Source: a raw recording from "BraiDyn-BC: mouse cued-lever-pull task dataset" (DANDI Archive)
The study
25 mice were imaged over 15 sessions while water-restricted and head-fixed, learning to pull a lever with the right forelimb within 1 s of a tone and hold it for water. The collection links cortex-wide activity to movement and to behavioural change during learning.

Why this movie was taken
It is one unselected clip from training day 6 (60 of 117 trials rewarded), awake female VGluT1-Cre::Ai162 mouse, 200 days old. GCaMP6s in excitatory neurons reports population calcium, not single cells, through the intact skull. Left panel: blue-excited fluorescence. Right: blue minus violet dF/F, brighter = more active, -9.0 to +32.2% against each pixel's 25th percentile in this clip; some blood-flow signal remains on vessels. Olfactory bulbs top, visual cortex bottom, left hemisphere left. 0-59.4 s, 199 frames, about 0.3 s each (9 raw frames averaged, so fast events blur); scale not recorded. Tones with successful pull: 11.0, 33.4 s; missed: 3.8, 28.5, 48.8 s. Water: 11.5, 33.6 s. Main lever pulls: 11.4-19.4, 34.7-41.1, 52.0-54.5, 55.4-59.4 s, with shorter ones between. Main licking: 11.1-20.6, 33.5-42.5, 50.8-54.4, 55.4-59.4 s, plus shorter bouts.

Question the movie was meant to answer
Does activity across dorsal cortex change around tones, pulls, licking and water, and if so where and when?

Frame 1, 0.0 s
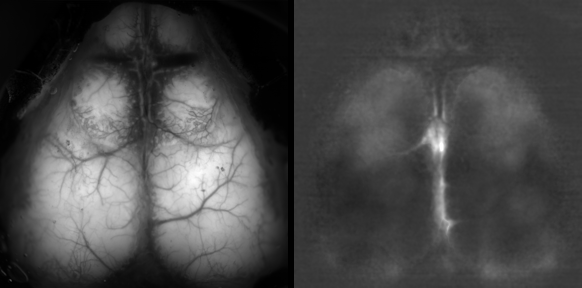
The excitatory neurons of the mouse's dorsal cortex are being filmed through intact skull, from the frontal motor areas behind the olfactory bulbs, through somatosensory cortex, to retrosplenial cortex at the midline and visual cortex at the back. When these neurons fire, calcium enters and GCaMP6s brightens, then decays by half in roughly 0.4-0.7 s in cortical neurons of other GCaMP6s mice (PMC4177405), so each patch reports pooled spiking and synaptic input from cell bodies, dendrites and axons. From other work, a tone-cued forelimb pull is expected to engage auditory and motor pathways, with left forelimb cortex controlling the right paw, while licking recruits anterolateral motor and orofacial areas on both sides. The experiment asks how these areas are recruited around cue, movement and water.

The mouse is licking as the clip opens (contacts 0.0-0.9 s), and the cortex is in a modest, uneven state: frontal motor and adjoining anterolateral sensory territories are mildly raised in both hemispheres, while parietal and medial posterior cortex sit lower and patches near the back edge are slightly raised. This rough symmetry fits orofacial drive from licking, though shared arousal could add to it. The strongest signal follows the midline sinus and its tributary veins, so it is probably residual blood-volume or oxygenation change, not neuronal firing.

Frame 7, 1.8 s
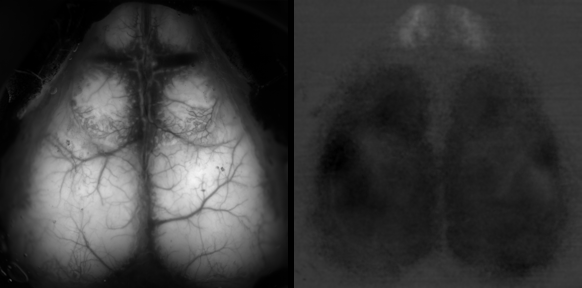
As a lick bout ends, excitatory activity passes from frontal and anterolateral cortex into paired somatosensory territories, probably mainly limb and trunk, before most of the dorsal cortex goes quiet together. The frontal signal fades first, while licking (to 0.9 s) and a momentary lever pull at 0.3 s are recorded. The somatosensory patches on both sides stay raised to about 1.2 s, then sink below their reference level by 1.8 s, lowest in lateral cortex, especially on the left. No listed tone has sounded yet, so this is probably activity tied to the end of that movement, or the mouse settling into quiet. The fast, shared fall suggests many neurons stopped firing together, though residual blood-flow signal may deepen it.

The olfactory bulbs do the opposite, brightening from about 0.9 s and staying up as cortex dims. Mitral and tufted cells express VGluT1, so a change in sniffing or odour input could drive this, but breathing is not shown. The midline sinus signal fades, returns and vanishes within about a second, disappearing as licking stops, which supports a vascular rather than neuronal origin.

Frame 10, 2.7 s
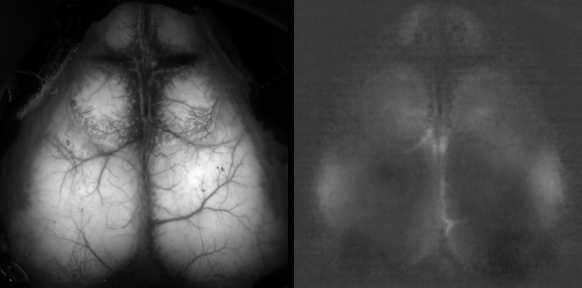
Excitatory neurons in frontal motor and lateral sensory cortex burst into activity in both hemispheres, within one frame of the quiet state, as the mouse begins a short lick bout (2.3-2.7 s). At 2.1 s, a frame that spans the first 0.3 s up to and including that first contact, the strongest signal lies along the lateral edges, probably whisker or other lateral somatosensory cortex, possibly reaching auditory cortex. Medial parietal cortex responds weakly, and visual cortex stays low. Frontal and lateral areas rise too closely together to say which led.

No listed tone has sounded, so the burst is not cue-evoked. Its symmetry, location and timing fit the start of an orofacial movement, with whisking and sensory feedback, or a brief arousal that also releases the licking.

Most of the burst is gone by 2.7 s, leaving weak lateral patches. Measured from the quiet level on either side, the signal halves in about 0.3 s, near the fast end of GCaMP6s decay in other mice (0.36 ± 0.30 s, PMC4177405), so the neurons probably stopped firing abruptly. The midline sinus brightens only at 2.4 s, after cortex and with licking, again pointing to a vascular origin.

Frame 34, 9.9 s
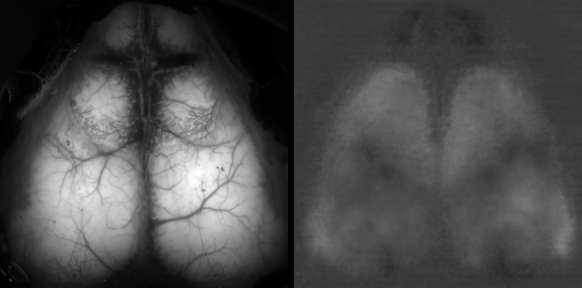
Forelimb, trunk and neighbouring somatosensory cortex falls into a deep trough in both hemispheres, already well under way before the missed 3.8 s tone, then activity returns with a lick bout. Frontal and anterolateral cortex sinks from 3.3 s and limb cortex by 3.6 s; at 3.9 s the loss is deepest there and milder in visual cortex. The tone therefore did not cause it and evokes no visible rise. The raw fluorescence also dims, so neurons probably fell quiet, with blood-volume change perhaps deepening the trough.

Recovery is patchy. A right lateral patch, probably barrel cortex, is raised at 5.1 s while cortex in front stays low. Lateral sensory and visual cortex follow on both sides by about 6 s, as licking starts (5.8-7.0 s), then paired medial patches, probably hindlimb or trunk, peak between 6.6 and 7.2 s around brief lever pulls at 6.1 and 7.0 s. At 8.4 s, with a single lick at 8.5 s, medial frontal, retrosplenial and lateral sensory cortex flash together for about 0.6 s while limb cortex stays low. Frontal motor cortex is broadly raised again by 9.9 s, before the next tone and with no lick or pull, so this last rise is probably spontaneous.

The olfactory bulbs rise and fall repeatedly, with no fixed relation to cortex.

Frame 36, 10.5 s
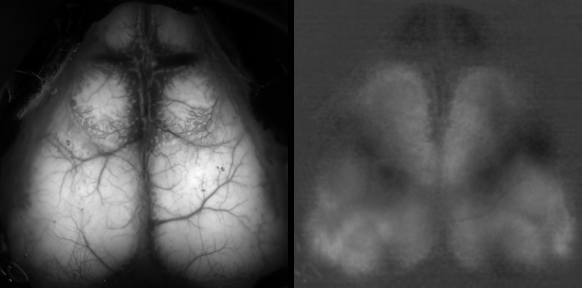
Excitatory neurons in visual cortex flare on both sides, more on the left, over a brief rise across nearly all of dorsal cortex. At 10.2 s the left posterolateral patch is brightest (about 28% against 19% on the right), probably primary and lateral visual areas. A small separate focus just anteromedial to it is probably a higher visual area driven with them. Frontal motor cortex rises in the same frame, so no order can be read. The 11.0 s tone has not sounded, no lick or pull contact falls within 0.9 s and little body movement is recorded, so a visual input or a spontaneous synchronous event is likelier than a cue or movement response.

By 10.5 s the shared rise has collapsed, about as fast as GCaMP6s can decay, so most neurons probably stopped firing almost at once. Visual patches and medial frontal cortex stay modestly raised, which supports longer firing there. Between them, forelimb and neighbouring lateral somatosensory cortex sinks, deepest on the right, leaving the sensorimotor band low just before the cue.

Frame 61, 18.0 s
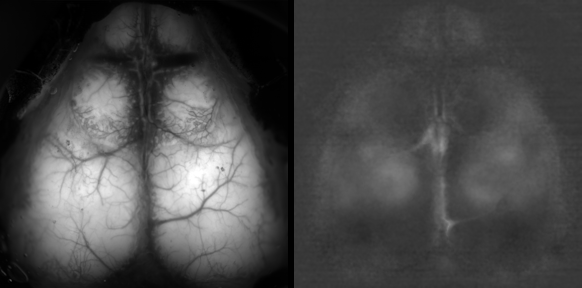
With the rewarded trial, cortical activity shifts from visual and medial frontal cortex into anterolateral and then limb and trunk territories. At the 11.0 s tone, limb and forelimb cortex lies in a deep trough on both sides, and no surge follows the sound; the trough lifts only from 11.4 s, after licking (11.1 s) and pulling (11.4 s) begin. By 11.7 s visual cortex has lost its flare and anterolateral frontal cortex is raised on both sides, fitting licking and orofacial drive, but tone, licks, pull and water are too close together to assign a cause. The sensorimotor band is higher on the right, so this frame does not show the left forelimb dominance expected for a right-paw pull.

That broad rise fades by 12.9 s. Paired, rounded patches remain, probably hindlimb and trunk somatosensory cortex, and strengthen by 14.4 s. They extend anterolaterally, probably into forelimb cortex, stronger on the left at 14.1-14.4 s but on the right at 15.6-17.4 s, and persist through 18.0 s while visual cortex stays low. Sustained bilateral input from bracing, posture and limb contact during holding and licking could maintain them. By 16.8-18.0 s lateral sensory cortex joins, while medial frontal cortex remains low. The midline sinus brightens from lick onset and wanes before the bout ends, consistent with a vascular response to starting movement.

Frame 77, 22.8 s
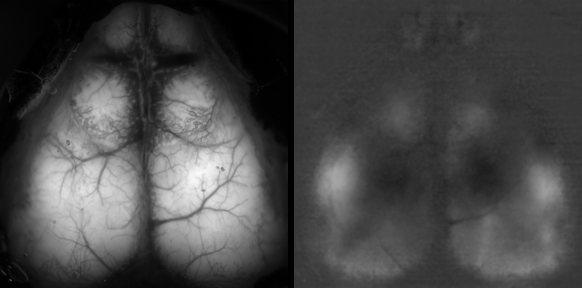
As holding and licking end, the cortex switches from limb and trunk territories to lateral sensory, medial frontal and visual areas. At 18.9 s, just before the lever is released, visual cortex and the olfactory bulbs join a broad rise. The limb and trunk patches weaken, fitting the loss of limb and postural input. During a short second pull (19.8-20.6 s), left forelimb and neighbouring lateral cortex stands above the right at 20.1 s, as expected if it serves the right paw, then fades.

After licking stops at 20.6 s, paired lateral patches, probably barrel cortex, are clear by 21.3 s and strongest by 21.9 s, especially on the left. Paired medial frontal patches, probably whisker motor cortex, become distinct at 21.9 s, the left first, and persist at 22.8 s. In other mouse studies, barrel cortex is strongly interconnected with whisker motor cortex (PMC6331430), so this sequence suggests whisking or spontaneous activity in that circuit; no tone, lick or pull is listed, though auditory cortex could contribute laterally. Visual cortex is also raised, on the right from about 21 s and on both sides by 22.8 s, while limb and trunk cortex sinks into a trough, supporting a link between its earlier activity and the hold.

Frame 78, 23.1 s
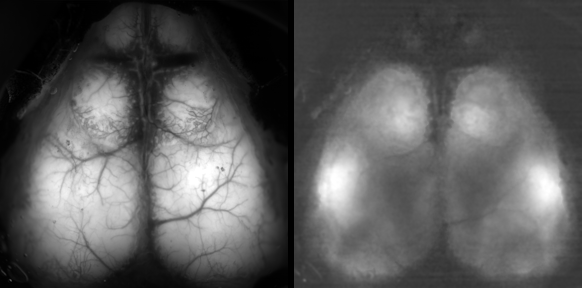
The putative whisker circuit fires much more strongly within one 0.3 s frame, on top of a rise shared by nearly all of dorsal cortex, just as the mouse starts to lick (23.2 s) and briefly pulls the lever (23.3-23.5 s). The paired lateral patches, probably barrel cortex, become the brightest areas. The medial frontal patches, probably whisker motor cortex, gain at least as much, spreading across frontal cortex on the left but staying a compact focus on the right. Because the same two pairs of patches strengthen together, the sensory–motor coupling suggested earlier gains support, though this step shows no order between them.

Limb and trunk cortex rises out of its trough but remains low, and visual cortex gains less, so the surge is not uniform. No tone is listed, so the likeliest cause is the self-initiated orofacial movement, with whisking, or the brief arousal that launches it. Whole-body movement is slight here, about a third of the session average, and the brain does not visibly shift, so the surge is probably real calcium rather than motion.

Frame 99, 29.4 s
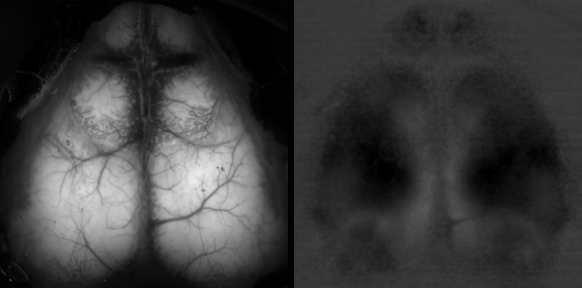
Limb, trunk and lateral sensory cortex falls quiet in both hemispheres around the missed 28.5 s tone, after two small movement bouts. The putative whisker surge has collapsed by 24.0 s, leaving left forelimb and neighbouring sensorimotor cortex far above the right (about 13% against 4%). Right-lever pulls are recorded at 23.3-23.5 and 24.4-24.7 s, so this is the left-sided activity expected from moving the right paw. By 25.2 s, paired patches in probable limb and trunk cortex and in visual cortex take over. The limb patches sink by 26.4 s. Licking at 27.1-27.8 s brings a new rise, first in visual cortex, stronger on the left, then in limb cortex, and both fade by 28.2 s, before the tone.

At 29.4 s, near the end of the response window, the sensorimotor trough is deep and symmetrical. Medial frontal and retrosplenial strips stay close to reference, so the loss is regional. Raw fluorescence also dims, supporting reduced firing, though blood volume may deepen it. Limb cortex was already falling when the tone sounded, as at the first missed tone, but sensorimotor cortex was also low at the rewarded tone, so the trough may reflect immobility or low arousal rather than failure to respond. The sinus flares at 24.0 and 27.3 s, each time during licking, and is probably vascular.

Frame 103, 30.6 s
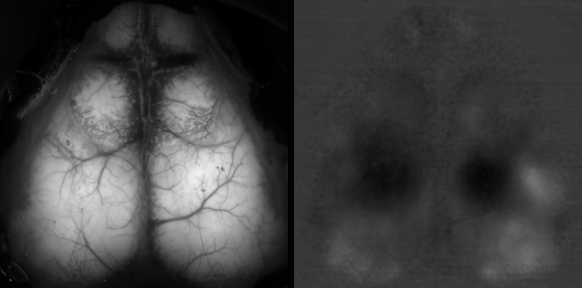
Excitatory activity returns to visual cortex first, then to one whisker territory, while medial limb and trunk cortex stays quiet. Paired posterolateral visual patches rise by 29.7 s and persist through 30.6 s, ending stronger and broader on the right. The trough lifts laterally and in front, shrinking to two rounded patches, probably hindlimb and trunk cortex, which deepen again by 30.6 s. The brief lift at 29.7–30.0 s coincides with a lick bout (29.6-30.0 s), just after the response window closed, so the mouse was able to act although it had missed the tone; the midline sinus flares with the licking.

By 30.6 s a compact focus, probably right barrel cortex, lights up with no left partner, and a fainter right medial frontal spot, possibly whisker motor cortex, accompanies it. Shared arousal or blood flow should act on both sides, so local firing is likelier, perhaps from left whisker movement or contact, or spontaneous. A right lateral patch also led recovery after the first missed tone. Two cases are too few to tie it to a miss, and this focus comes about 2 s after the tone, too late for a direct auditory response.

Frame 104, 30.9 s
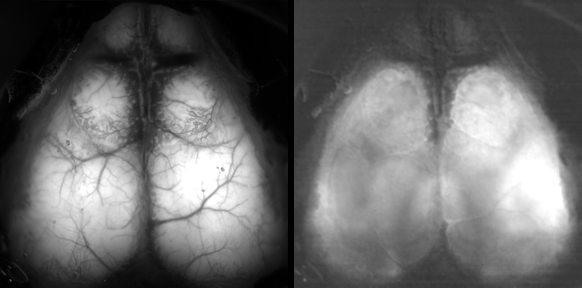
Excitatory neurons in right barrel cortex now fire far more strongly, and most of dorsal cortex rises with them within one 0.3 s frame, just before a lick at 31.3 s. The small focus that appeared alone at 30.6 s has grown to fill right lateral sensory cortex, saturating the display and perhaps reaching secondary somatosensory or auditory areas. Raw fluorescence brightens there by a similar amount, supporting a real calcium rise.

Right frontal motor cortex, including the faint whisker-motor spot, and right forelimb cortex are the next most active areas and exceed their left partners. In other mouse studies, a whisker deflection activates barrel cortex and then whisker motor cortex (PMC8285666), too quickly to resolve here. The right-sided start fits left whisker contact or movement, followed by arousal or wider movement that ends in the lick; whiskers are not shown, and no tone or pull is listed.

The limb and trunk troughs are abolished, rising to about 19-24%, and visual cortex gains least. The brain does not visibly shift, and motion would not explain the strong right lateral bias.

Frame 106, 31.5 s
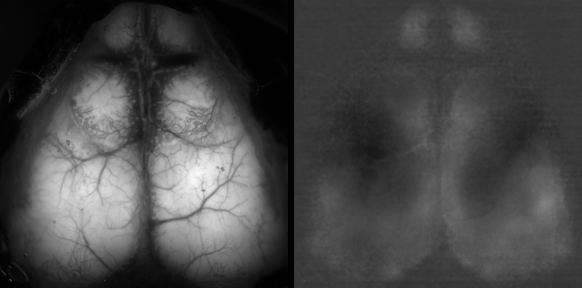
The cortex-wide surge ends within about 0.6 s, and the right lateral sensory territory is the last strongly active part of cortex. At 31.2 s, as a brief lick contact is recorded (31.3 s), most of dorsal cortex has dimmed, but this patch still stands out, and by 31.5 s only a compact posterior core, probably in barrel cortex, remains above a weak left counterpart. Raw fluorescence dims too, so firing probably dropped. The signal halves in roughly 0.3-0.5 s, within the range of GCaMP6s decay in other mice (PMC4177405), which fits neurons across cortex falling silent almost together; the lingering focus marks where firing lasted longest.

Limb and trunk cortex sinks back into its trough on both sides, with the left trough deepest anterolaterally, probably near forelimb cortex. Medial frontal and retrosplenial strips stay modestly raised, so the trough is again regional. The paired olfactory bulbs brighten as cortex dims, perhaps from sniffing, which is not shown. No tone is listed here; a single lick after so large a surge suggests that the size of the surge does not set how long the mouse licks.

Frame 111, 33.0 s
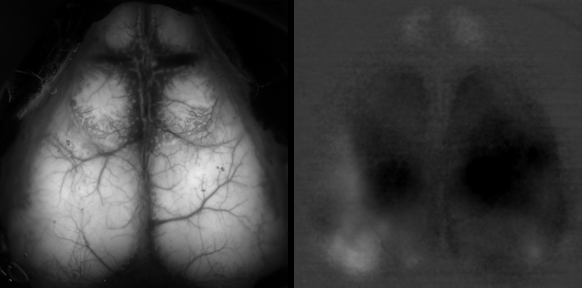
Excitatory neurons across limb, trunk and neighbouring sensory cortex fall into a deeper trough on both sides, and activity shifts to the back of the brain before the 33.4 s tone. The right barrel focus shrinks at 31.8 s and is essentially lost by 32.1 s, when the trough is widest and frontal motor cortex has also dropped below reference. The trough lifts briefly at 32.4 s, then deepens again, more on the right. Blood volume rising after the earlier right-sided firing may exaggerate that asymmetry. The sinus flare at 32.1 s coincides with a single lick (32.2 s), so it follows movement even though cortex is quiet, and is again probably vascular.

Visual cortex is mildly raised on the right, then on both sides at 32.4 s. After fading, it flares on the left at 33.0 s with only a faint right partner. A left lateral sensory strip, perhaps barrel or auditory cortex, strengthens from 32.7 s. This one-sidedness favours local firing, visually driven or spontaneous.

Sensorimotor cortex was equally low when the rewarded 11.0 s tone sounded, so a trough does not by itself mark a miss; in other mice, large slow swings like these characterise quiet wakefulness (PMC6331430).

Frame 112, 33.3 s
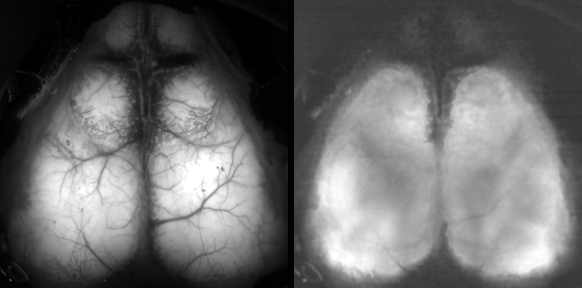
Excitatory neurons across nearly all of dorsal cortex leave the trough within one 0.3 s frame, around the rewarded 33.4 s tone. Visual cortex and the lateral sensory strip, probably barrel or auditory cortex, are now the most active territories. Both were already raised on the left at 33.0 s, and the right posterolateral visual patch has grown from a faint spot into a strong partner. Paired medial frontal patches, possibly whisker or secondary motor cortex, join them. Limb and trunk cortex rises too but remains relatively low, and left forelimb cortex does not stand out.

The frame is labelled 0.1 s before the tone, but its averaging window may include tone onset and the first lick and short pull at 33.5 s. A sound response, movement preparation and spontaneous arousal therefore cannot be separated here. Yet the tones at 3.8, 11.0 and 28.5 s drew no comparable rise, whereas similar surges met lick onsets at 2.1 and 23.1 s, so the start of movement explains it better than the sound. Raw fluorescence brightens by the same amount without a visible shift of the brain, supporting real calcium entry. The olfactory bulbs barely change, so they do not share this surge.

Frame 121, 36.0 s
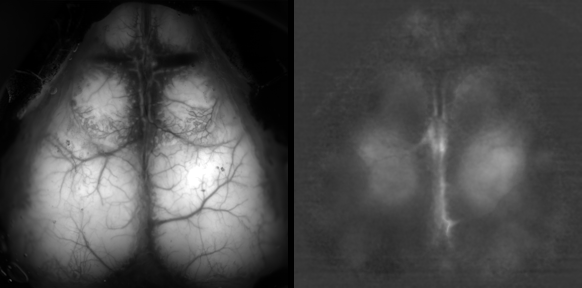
Excitatory activity moves from visual and lateral sensory cortex into limb and trunk cortex, repeating the sequence of the first rewarded trial. The surge is already weaker at 33.6 s, as licking starts and water arrives, and has mostly faded by 33.9 s, leaving lateral, visual and medial frontal remnants. Rounded patches, probably hindlimb and trunk, appear on both sides from 34.2 s, within a second, smaller cortex-wide rise that peaks at 34.5 s. They precede the 34.7 s main pull, so the long hold did not start them; the brief rewarded pull at 33.5 s, licking or posture may have.

By 34.8 s the patches are clear and extend anterolaterally, probably into forelimb cortex, while visual cortex falls. Frontal activity then wanes, leaving the limb patches prominent at 35.4 s and weaker but present at 36.0 s. Two trials now link them to holding and licking. The hindlimb and trunk patch is stronger on the right, while forelimb cortex is only slightly stronger on the left at 34.8-35.1 s, so left forelimb dominance is weak at most.

The olfactory bulbs brighten until 34.5 s, then fall sharply by 35.1 s, possibly with sniffing. The sinus and its tributaries are bright from 34.2 s, probably a blood-flow change accompanying movement.

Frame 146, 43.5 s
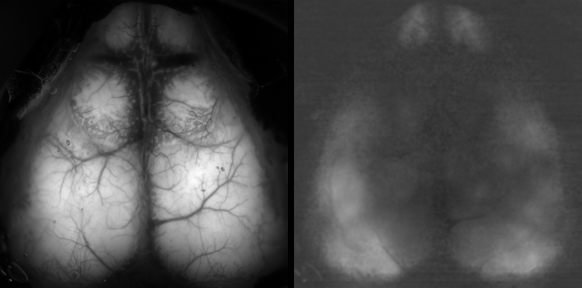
Cortical activity again moves from limb and trunk territories to the sides and back of the brain as holding and licking end. The paired patches, probably hindlimb and trunk cortex, have already weakened by 37.2 s and stay modest through 41.1 s, although the main pull lasts until then. Sustained postural input therefore doesn't fully explain their strength; adaptation or less bracing could lower it.

By 41.1 s, activity spreads into anterolateral cortex on both sides, while visual cortex is low. When a second pull begins (41.7-42.6 s), left forelimb cortex is briefly stronger than the right, as expected for the right paw; by 42.3 s, with pulling and licking still under way, the right is stronger. Orofacial drive and the renewed pull could both maintain this activity, and the frames cannot separate them.

At 43.5 s, about a second after both licking and pulling stop, the limb patches are nearly gone. Visual cortex is strong on both sides, with a left lateral patch, probably barrel cortex. This repeats the first trial's switch toward lateral and visual cortex, but medial frontal foci are not yet clear. The olfactory bulbs are mostly raised from 38.4 s, possibly with sniffing.

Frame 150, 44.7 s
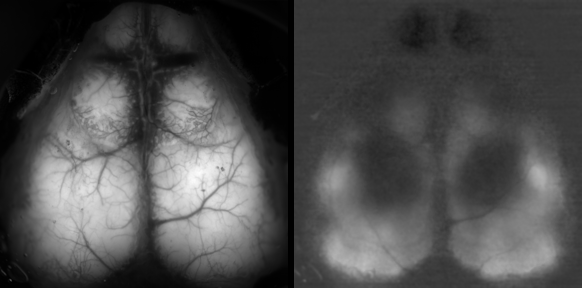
The putative whisker circuit engages on both sides within about two seconds of the end of licking, then visual and retrosplenial cortex join. The broad left lateral signal condenses into a compact focus, probably barrel cortex, by 44.1 s. A right partner grows and is the stronger by 44.4 s. Paired medial frontal foci, probably whisker motor cortex, emerge faintly from 43.8 s and are clear by 44.4 s, so both rewarded trials now show this switch. The left lateral signal came first, but a lag of hundreds of milliseconds is too slow for direct synaptic drive, so whisking or a change of state may engage both areas.

Visual cortex first dims, then rebounds by 44.7 s together with a medial, probably retrosplenial, strip. Limb and trunk cortex stays in a sharply bounded trough, making this rise regional. The olfactory bulbs fall below reference, perhaps because sniffing has waned.

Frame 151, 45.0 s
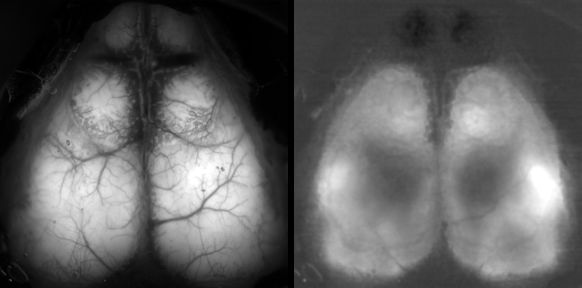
Excitatory neurons in the putative whisker circuit fire much harder within one 0.3 s frame, carried on a rise across most of dorsal cortex, as the mouse starts licking (45.1 s) and touches the lever (45.2 s). The right lateral focus, probably barrel cortex, doubles from about 15% to 31%, saturates the display at its core and spreads along the lateral edge, perhaps into secondary somatosensory or auditory cortex. Its left partner gains less. The right medial frontal focus, probably whisker motor cortex, also exceeds the left, so the sensory and motor sites share a bias within one hemisphere, as at 30.9 s. That fits coupled firing, perhaps from left whisker movement or contact, though whiskers are not shown. No tone is listed, so this surge belongs to a self-initiated movement or to the arousal that starts it, and its right bias is opposite to that expected from the right paw.

The limb and trunk trough shrinks to a rounded core on each side. Visual cortex gains nothing, and the olfactory bulbs stay low, so this is not a uniform light change. The brain does not visibly shift and the raw fluorescence rises equally, so motion is an unlikely source.

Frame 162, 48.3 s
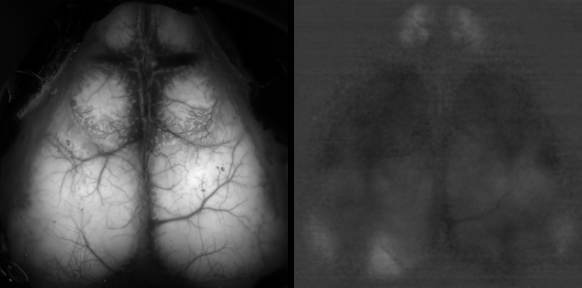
Activity flips from the putative whisker circuit into limb and trunk cortex, then drains from most of dorsal cortex before the 48.8 s tone. By 45.6 s, during licking (to 46.0 s), the whisker foci have faded into a weaker frontal and lateral rise, while limb cortex is still low. By 46.2 s that trough has reversed into paired patches, probably hindlimb and trunk, continuous with anterolateral, probably forelimb, cortex. They peak near 47.1 s, stronger on the right and as strong as in the rewarded hold, and outlast the frontal signal at 47.7 s. Only one lick contact (47.0 s) and no pull fall at that peak, so neither holding nor sustained licking is needed: a posture shift or stepping could drive these areas, and body movement is about average for the session here.

The former right lateral focus falls below reference at 47.7 s, perhaps from delayed blood inflow or reduced firing after the burst. By 48.3 s the limb patches are nearly gone, leaving frontal cortex low and a left posterior visual focus. The olfactory bulbs stay raised from 46.8 s.

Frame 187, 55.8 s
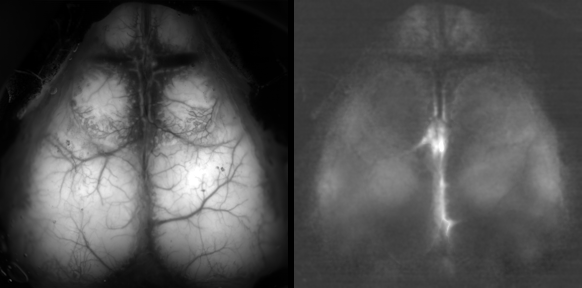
Limb, trunk and anterolateral cortex is recruited during a self-initiated pull and lick bout without water, so this pattern accompanies movement and does not need reward. After the missed 48.8 s tone, the mouse licks briefly (49.2-49.4 s) without pulling, and only weak limb patches appear at 49.2-49.5 s; a miss is therefore not complete inaction. By 50.7 s, just as the next licks begin, anterolateral sensorimotor cortex is in a deep bilateral trough, with a right visual focus. The trough fills over the next second around a short pull (51.3-51.6 s), and by 52.2 s, with licking and the long pull under way, frontal, limb and visual cortex are raised on both sides. The limb patches persist at 53.4 s as visual cortex fades.

The lateral foci, probably barrel cortex, strengthen at 54.3 s as the bout is ending and become intense by 54.6 s, with paired medial frontal foci, probably whisker motor cortex, lasting through the pause to 55.2 s. This is the third such switch, and faster than before, so whisking at movement's end is plausible. When pulling and licking resume, the foci have largely faded by 55.8 s, leaving modest limb and lateral signal. The sinus brightens at the start of both bouts and is lost in the pause, suggesting a movement-linked vascular signal.

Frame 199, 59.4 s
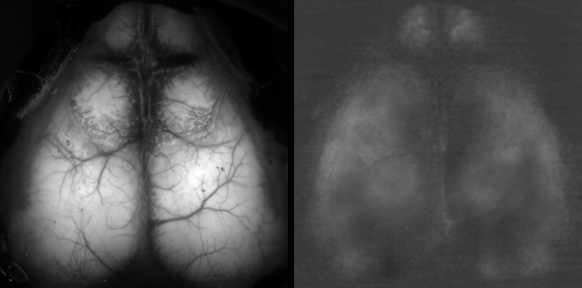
Limb and trunk cortex stays modestly active on both sides through this second uncued pull and lick bout, while lateral sensory and visual activity comes and goes. The paired limb patches become ring-like by 57.6–58.2 s, their rims more active than their cores, perhaps because neighbouring body-part maps receive different input. They weaken by 59.4 s with the pull still listed, again arguing against steady drive from holding.

The lateral foci, probably barrel cortex, are raised at 56.4 s, dip at 57.0 s, peak again at 57.9 s, stronger on the right, and fade by 59.4 s, without distinct medial frontal partners. Whisking during movement could explain them, so they do not simply mark its end. Visual cortex rises at 56.4 s, then on the left from 57.3 s and on both sides by 58.2 s. By 59.4 s anterolateral cortex is among the most raised areas, fitting orofacial drive during licking, and medial frontal cortex is low.

The sinus signal is lost by 57.6 s while licking and pulling continue and returns only briefly at 59.1 s, so it marks the early seconds of a bout rather than movement itself. The olfactory bulbs dip, then rise from 57.6 s.

